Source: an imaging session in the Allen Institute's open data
# In a running mouse, strong gratings quiet most visible interneurons of upper visual cortex

Inhibition is usually pictured as rising with sensory drive. In the upper 300 µm of this mouse's primary visual cortex, most of the inhibitory neurons that could be seen did the opposite. As a group they were busy in front of an empty grey screen, busier still for a very faint grating, and quiet for a bold one. Only one cell in nine preferred strong gratings.

The obvious reading is that this minority silences the majority. Two observations complicate it. Rapidly drifting gratings shut the majority down fastest, although they drove the minority only weakly. And the minority had a second trigger that needed no grating: on the grey screen, it burst when the mouse broke off a run or began one.

## The circuit and the experiment

Cortical interneurons divide their work. Parvalbumin (PV) cells inhibit the cell bodies of excitatory neurons, and somatostatin (SST) cells inhibit their dendrites. Cells containing vasoactive intestinal peptide (VIP) mainly inhibit SST cells, which inhibit them in return. Two further families, Lamp5 and Sncg, include most neurons of layer 1. Earlier work found that VIP cells in mouse visual cortex respond to low contrast and are suppressed by high contrast, whereas SST cells need high contrast (Millman and colleagues, eLife, 2020). Their mutual inhibition is thought to switch the cortex between amplifying weak input and restraining strong input.

Here the calcium indicator jGCaMP8s was targeted to all inhibitory classes at once, in a five-month-old male. Eight planes, each 400 µm wide and lying 24 to 284 µm deep, were imaged about 11 times a second for an hour. They held 518 cell bodies, counting cells seen in two planes once. No molecular identities came with the recording, so every assignment to a class below is a guess.

The mouse had no task. It watched 1,094 drifting gratings in eight directions, each lasting two seconds and followed by a second of grey. On 26 further blank trials the screen stayed grey. One block varied contrast from 5 to 80% at a drift rate of 1 Hz. Another varied drift rate from 1 to 15 Hz at 80% contrast. Both were repeated after six minutes of grey. The logged stimulus times ran 20 seconds early, and the labels of individual gratings were missing. Both were reconstructed from the protocol and checked against the responses.

This mouse ran for 84% of the session, typically at 43 cm/s, so what follows describes a highly active animal. Activity is given as fluorescence above baseline (% ΔF/F), and changes as percentage points on that scale. "Inferred firing" is a rough estimate that discounts the slow decay of calcium.

## Four interneurons in five prefer faint gratings

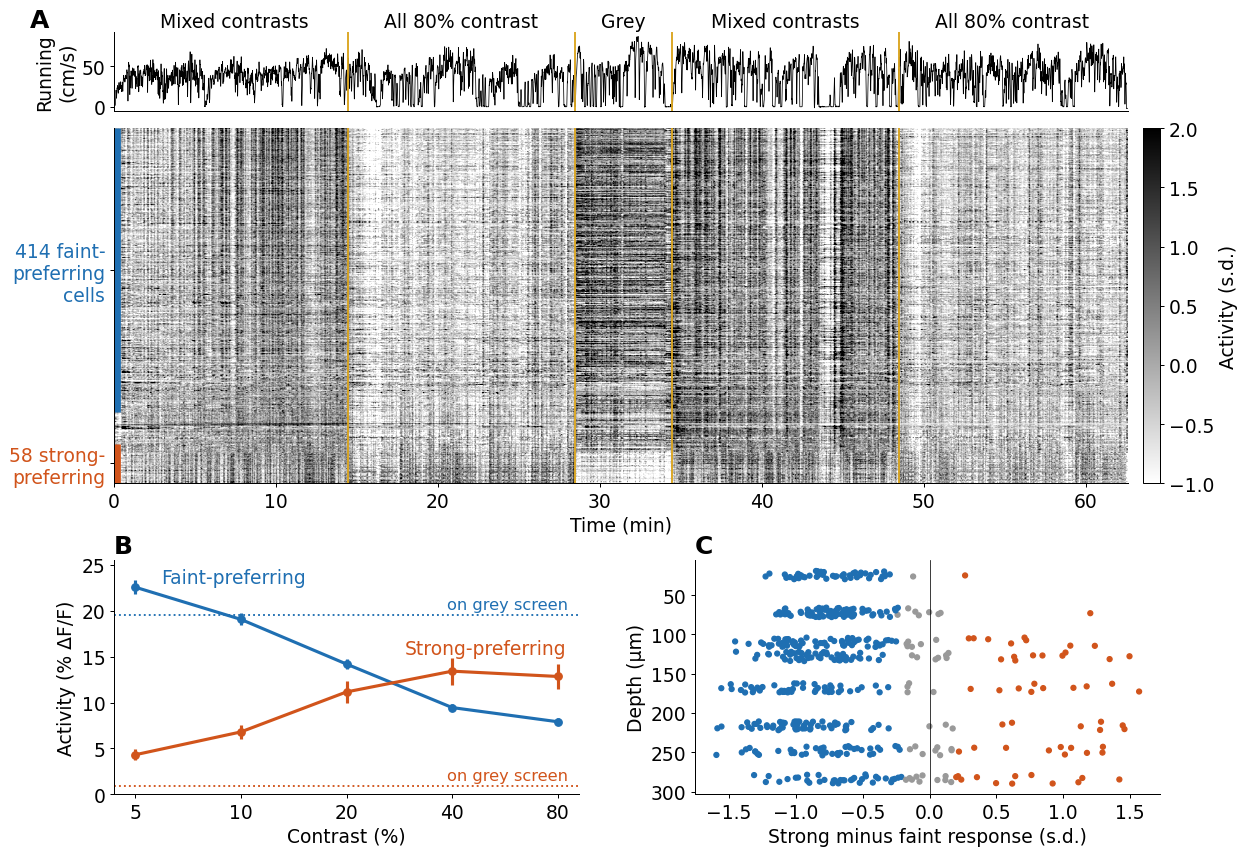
The preference is visible across the whole hour (panel A, one row per cell). Most cells light up during the grey interval and fade during the blocks of uniformly high contrast. A thin band of cells does the reverse.

Of the 518 cells, 414 (80%) were significantly more active at 5–10% contrast than at 40–80%. These are the faint-preferring cells. Another 58 (11%), the strong-preferring cells, showed the opposite, and 46 showed neither. Two thirds of all cells peaked at 5%, the lowest contrast offered.

The faint-preferring cells averaged 19.5% ΔF/F on grey, 22.6% at the lowest contrast and 7.9% at the highest (panel B). Their main signal is therefore a withdrawal of ongoing activity, and four in five of them fell below their grey level. The strong-preferring cells were nearly silent on grey, at 0.9%, and climbed to 13.4% at 40% contrast, where they saturated.

Running could have faked this, because in these blocks the mouse sped up by 10–14 cm/s for gratings of 5–20% contrast and not at all for those of 80%. But during uninterrupted running, with speed accounted for, the split was still 385 cells to 69. The majority also kept its preference on the few trials when the mouse stood still, at much lower overall activity. The surrounding mesh of labelled processes preferred faint gratings too, yet subtracting its glow in full still left 359 cells to 82.

The two groups resemble the published VIP and SST profiles. The size of the majority is the surprise, because VIP cells are a minority of interneurons. Other classes probably join in. Sncg cells are known to be suppressed by gratings, as are some Lamp5 cells (Bugeon and colleagues, Nature, 2022). Visibility probably matters as well. Among the brightest third of cells in each plane, 89% preferred faint gratings, against 74% of the dimmest third. Fast-spiking PV cells, which tend to give weak calcium signals, may be undercounted. The 80% describes the cells that could be seen and does not measure total inhibition.

## The top of the cortex has almost no strong-preferring cells

The two groups were unevenly layered (panel C above). At 24 and 72 µm, in and around layer 1, only 2 of 130 cells preferred strong gratings. From 110 µm down, 56 of 388 did (14%), reaching 21% in the deepest plane. The faint-preferring share fell from 96% at the top to 62% at the bottom. Dimmer images at depth do not explain this: among cells of middling brightness, at most one of 39 shallow cells preferred strong gratings, against 21 of 133 deeper ones.

The threshold for suppression changed less. Faint-preferring cells had completed half their decline by about 15% contrast in the upper four planes and about 20% in the lower four.

This fits the known anatomy, in which SST and PV cell bodies are essentially absent from layer 1. It also suggests that layer 1 interneurons share the VIP-like dislike of contrast, at least during running. If so, a bold scene lifts their inhibition from the dendritic tufts of excitatory cells, perhaps just as SST axons take over there.

## Fast gratings silence the majority while driving the minority weakly

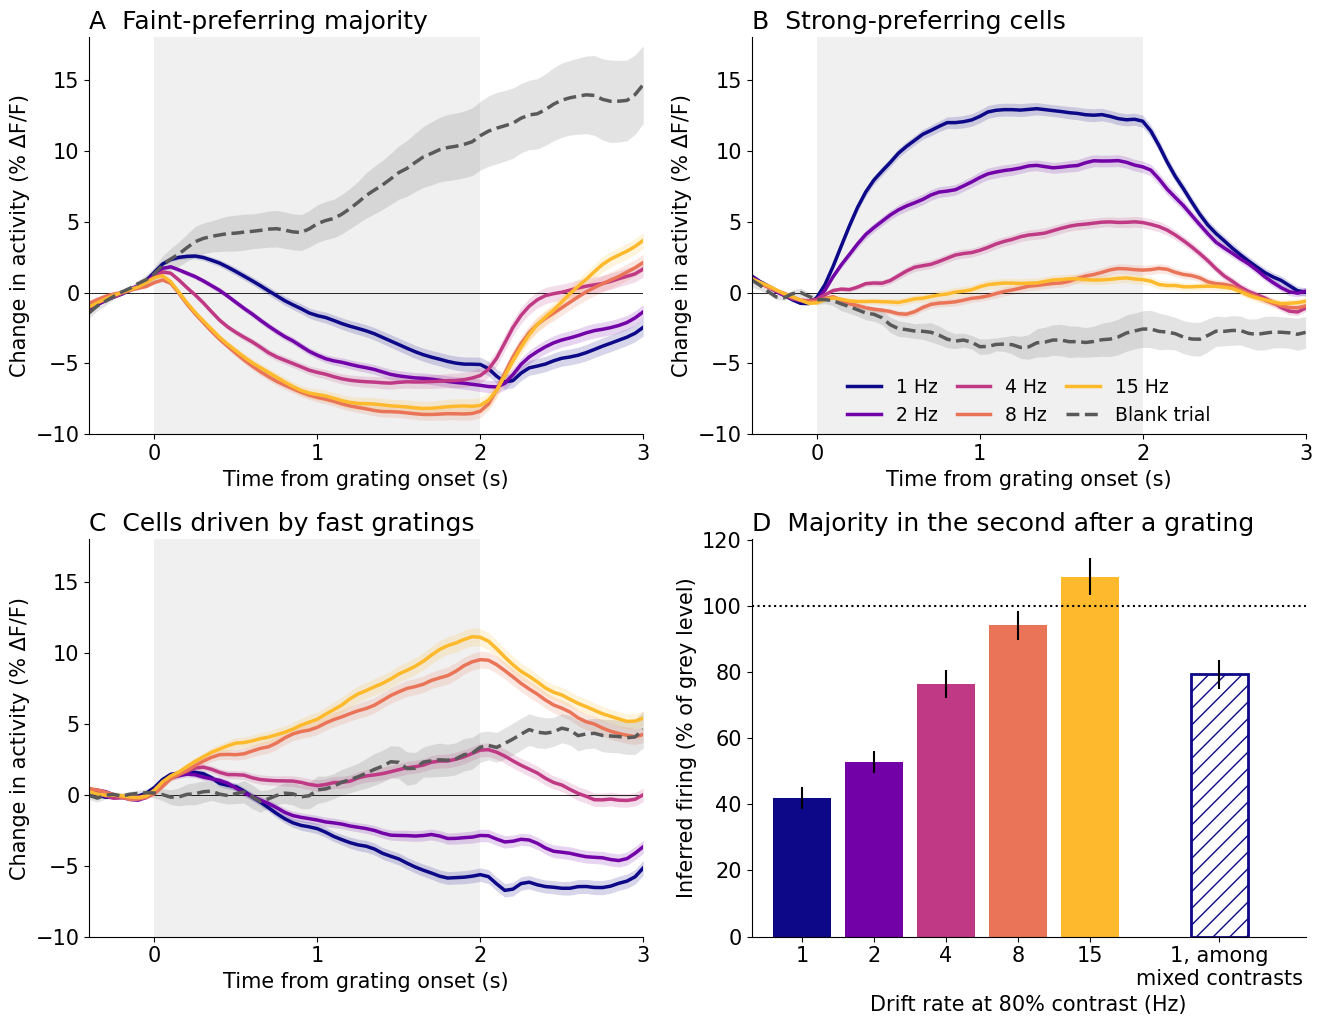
If the strong-preferring cells cause the suppression, a stimulus that drives them less should suppress less. Drift rate provides that test, and the prediction failed.

The strong-preferring cells wanted slow motion (panel B). Compared with blank trials, on which their calcium kept falling from the previous grating, they gained 14.6 points for 1 Hz gratings, 5.9 for 4 Hz and 3.0 for 15 Hz. The group thus kept a fifth of its response, or two fifths with the surrounding glow fully subtracted. About half its cells still responded significantly at 8–15 Hz.

Suppression of the majority nonetheless became quicker and more widespread (panel A). Of the 414 faint-preferring cells, 220 fell significantly at 1 Hz and 331 at 15 Hz. Leaving aside a small subgroup described below, the fall was half complete after 1.25 seconds at 1 Hz and after 0.48 seconds at 15 Hz, when the minority had barely begun to respond. Inferred firing tells a more modest story: it sank to 15–24% of its grey-screen level at every drift rate. By either measure, suppression stayed strong as its supposed source faded. The same held during uninterrupted running.

Fast gratings thus leave most of this inhibitory network quiet. At 8–15 Hz, 407 of the 518 cells fell from their starting level and only 64 rose. The suppression could come from interneurons that were too deep or too dim to see, or from those that still responded. Alternatively, the cells may lose an excitatory input that is active on grey and switched off by contrast. Calcium cannot distinguish added inhibition from lost excitation. The result does show that the majority's silence is no simple mirror of the local SST-like population.

## The majority recovers sooner after fast gratings

Drift rate also shaped how the majority recovered (panels A and D above). In the second after a 15 Hz grating ended, these cells regained 10.2 points. After a 1 Hz grating they regained only 1.2. Late in that second, 256 of 382 cells were significantly more active after fast gratings than after slow ones, and only 14 showed the reverse.

Inferred firing agreed. It returned to 108% of the grey-screen level after 15 Hz gratings and to only about 40% after 1 Hz gratings. The difference was unchanged when the mouse ran throughout.

Lingering inhibition from the strong-preferring cells is a tempting explanation, but it fits poorly. The identical 1 Hz, 80% grating also appeared in the mixed-contrast blocks, where it drove those cells just as hard. There the majority regained 3.7 points, and its inferred firing returned to 79%. Nor did trials with a larger minority response bring slower recovery. Recovery therefore depends on context as well as drift rate. One guess is that excitatory input rebounds after fast gratings and adapts during long runs of bold ones.

The after-effect may be short. In the majority's calcium signal, the previous grating's contrast carried 59% of the weight of the current one. In inferred firing it carried only 9%, so much of that longer memory may be lingering calcium.

## A small group turns on when the others turn off

Thirty-eight cells (7%) were selectively excited by fast gratings (panel C above). In the last second of the stimulus they stood 7.8 points above their starting level at 8–15 Hz, and 4.0 points below it at 1 Hz. The same contrast could thus excite or suppress them, depending on speed. Fast gratings also made the mouse accelerate by about 10 cm/s, but the cells still gained 6.7 points on trials when it slowed.

The preference was repeatable. All 31 cells that met the criterion in the first drift-rate block behaved the same way in the second. The group lay mostly deep, making up 11% of cells below 150 µm and 4% above.

Thirty-two of the 38 belonged to the faint-preferring group, which is evidently not uniform. These cells are active for faint gratings and for fast ones, the two conditions in which the strong-preferring cells respond least, so the SST-like population may control them. They probably also receive their own excitation, since fast gratings lifted them above blank trials. They are candidates for suppressing their neighbours during fast motion.

## On grey, the strong-preferring cells burst when the mouse stops or starts

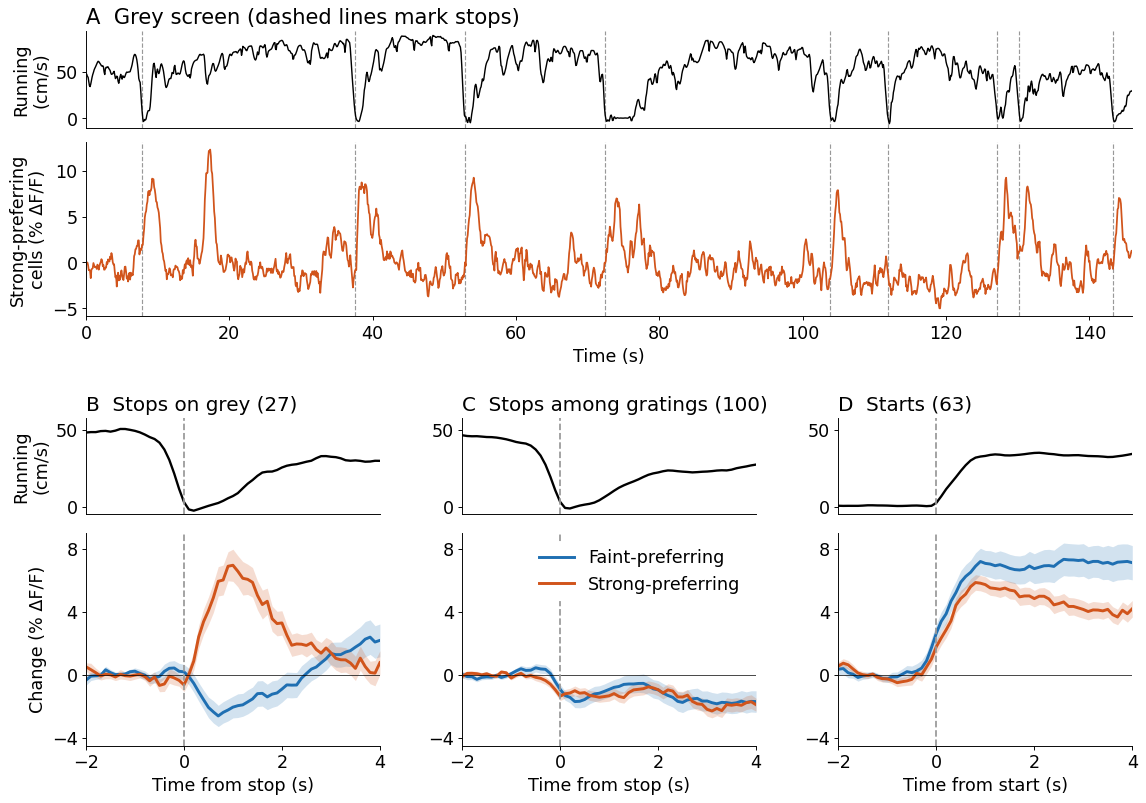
During the six minutes of grey, the strong-preferring cells were silent apart from sharp, shared bursts. These tended to follow interruptions of running (panel A). The mouse stopped 27 times, typically for about a second, and the group's activity rose after 24 of those stops.

The burst began about 0.2 seconds after the wheel halted, peaked near one second and had largely faded by two and a half (panel B). It averaged 5.7 points, about two fifths of the response to a slow, bold grating. Randomly shifted stop times stayed within 2 points of zero. Twenty-six of the 58 cells took part significantly. The 14 keenest, chosen on half of the stops, rose by 21 points on the other half, more than for the grating.

Meanwhile the faint-preferring cells dipped by 1.9 points on average, with 137 falling significantly and 74 rising. A halt thus briefly tipped the network in the same direction as a strong stimulus. Larger bursts did not, however, bring larger dips.

The burst did not require setting off again, since it also appeared in 8 of the 10 pauses that lasted about two seconds or more. But setting off triggered one of its own: seven of eight starts after long pauses on grey brought a burst, and the average was similar, at 5.9 points. Movement of the brain is an unlikely cause. The burst lagged the halt, subsided in long pauses while the mouse was still standing, and was about nine times larger in the cell bodies than in the tissue around them.

After 100 comparable stops during the grating blocks, the same cells instead fell by 1.3 points relative to their usual visual response (panel C). The loss of running's boost to that response may have masked a burst.

Release from the VIP-like majority is an unlikely general explanation, because at starts the majority rose too. The cells may instead be excited by a change of posture, or by an accompanying blink or eye movement. Rapid eye movements are known to drive visual cortex even on a grey screen (Miura and Scanziani, Nature, 2022). No eye measurements were available, so this remains open.

## Both groups rise together when running starts

When the mouse set off after a pause of at least two seconds, the opposition between the groups disappeared (panel D above). Across 63 starts, mostly during the grating blocks, 443 cells (86%) rose significantly and only 4 fell. About 60% still rose with the surrounding glow fully subtracted. The faint-preferring cells gained about 7 points and the strong-preferring cells about 6, beyond what the stimulus predicted. The minority's rise persisted among gratings but faded within three seconds on grey.

The rise became detectable about 0.1 seconds before the wheel moved. That is a single imaging frame, and postural adjustments could have begun earlier.

A pure disinhibition scheme predicts that running raises VIP cells and lowers SST cells. The joint rise agrees better with reports that running increases VIP, SST and PV activity together during visual stimulation (Pakan and colleagues, eLife, 2016). A shared arousal or motor signal probably sets the overall level of activity, while the stimulus decides which group carries it.

## Each group is largely stable and acts together across the field

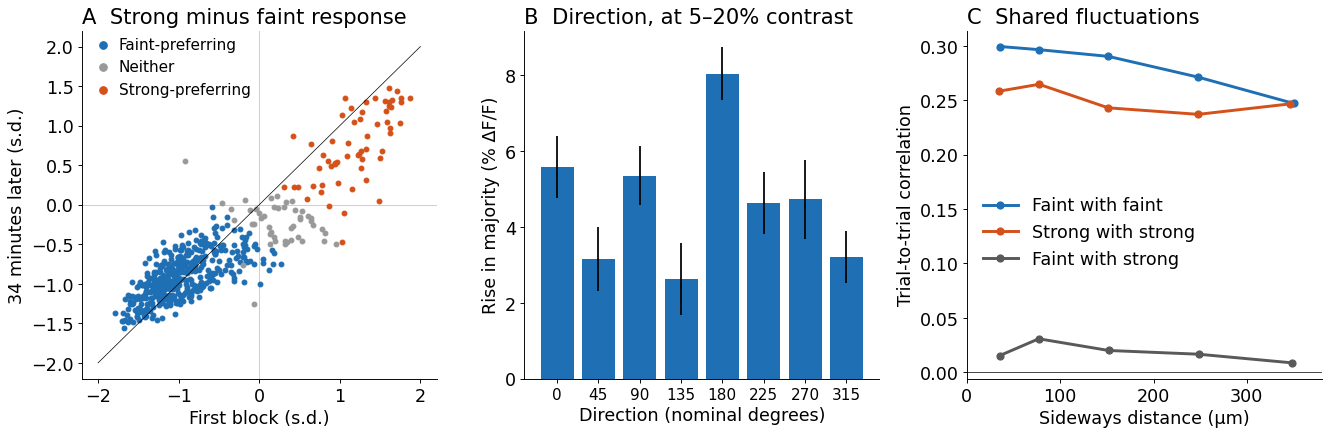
Cells largely kept their contrast preference over the 34 minutes between blocks (panel A; correlation across cells 0.86). Drift-rate preference was even steadier, at 0.95. The changes that did occur ran mostly one way. Of 376 cells that preferred faint gratings in the first block, 375 still leaned that way in the second. Of 75 that initially preferred strong gratings, only 55 did. Their activity during faint gratings doubled while that during strong ones held steady, perhaps through a shift in arousal.

Direction preference was looser. Among 329 cells tuned in the first contrast block, 47% kept exactly the same best direction, against 18% expected by chance. The majority shared a bias (panel B). At 5–20% contrast, one direction raised its activity by 7.9 points, against 4.2 for the others, and that direction won in both contrast blocks separately. It is nominally back-to-front motion, whereas published VIP cells favour front-to-back. Because the direction labels were reconstructed, the bias is secure but its apparent reversal is not.

Group membership mattered far more than distance (panel C). With stimulus and running effects removed, trial-to-trial fluctuations correlated at 0.24 among faint-preferring cells, 0.21 among strong-preferring cells and 0.03 between the groups. For faint-preferring pairs in nearby planes, the correlation fell only from 0.30 within 50 µm to 0.25 beyond 300 µm sideways. Depth counted for more: pairs stacked over 120 µm apart correlated at 0.21. The strong-preferring cells were scattered among the others, without clustering.

During steady running in the contrast blocks, the two groups' average inferred firing was weakly opposed, correlating at −0.23 for faint gratings and −0.27 for strong ones, as mutual inhibition would predict. The wide reach of correlations within each group suggests common input that varies with layer, although unmeasured arousal and the shared glow could contribute.

## What the circuit appears to do

In this one running mouse, contrast mainly changed which interneurons were active. A large population, reaching up into layer 1, was active when there was little to see. A smaller and deeper one took over for slow, bold patterns, and a third small group answered fast motion. If the majority is largely disinhibitory, as VIP cells are, its activity would keep the cortex sensitive while the scene is faint. Excitatory cells were not recorded, so that consequence is untested here.

Mutual inhibition between VIP and SST cells can account for the contrast curves. It does not readily explain why fast gratings silence the majority soonest while driving its presumed opponents weakly and late. That points to a further source of suppression, or a loss of excitatory drive, which this recording could not identify.

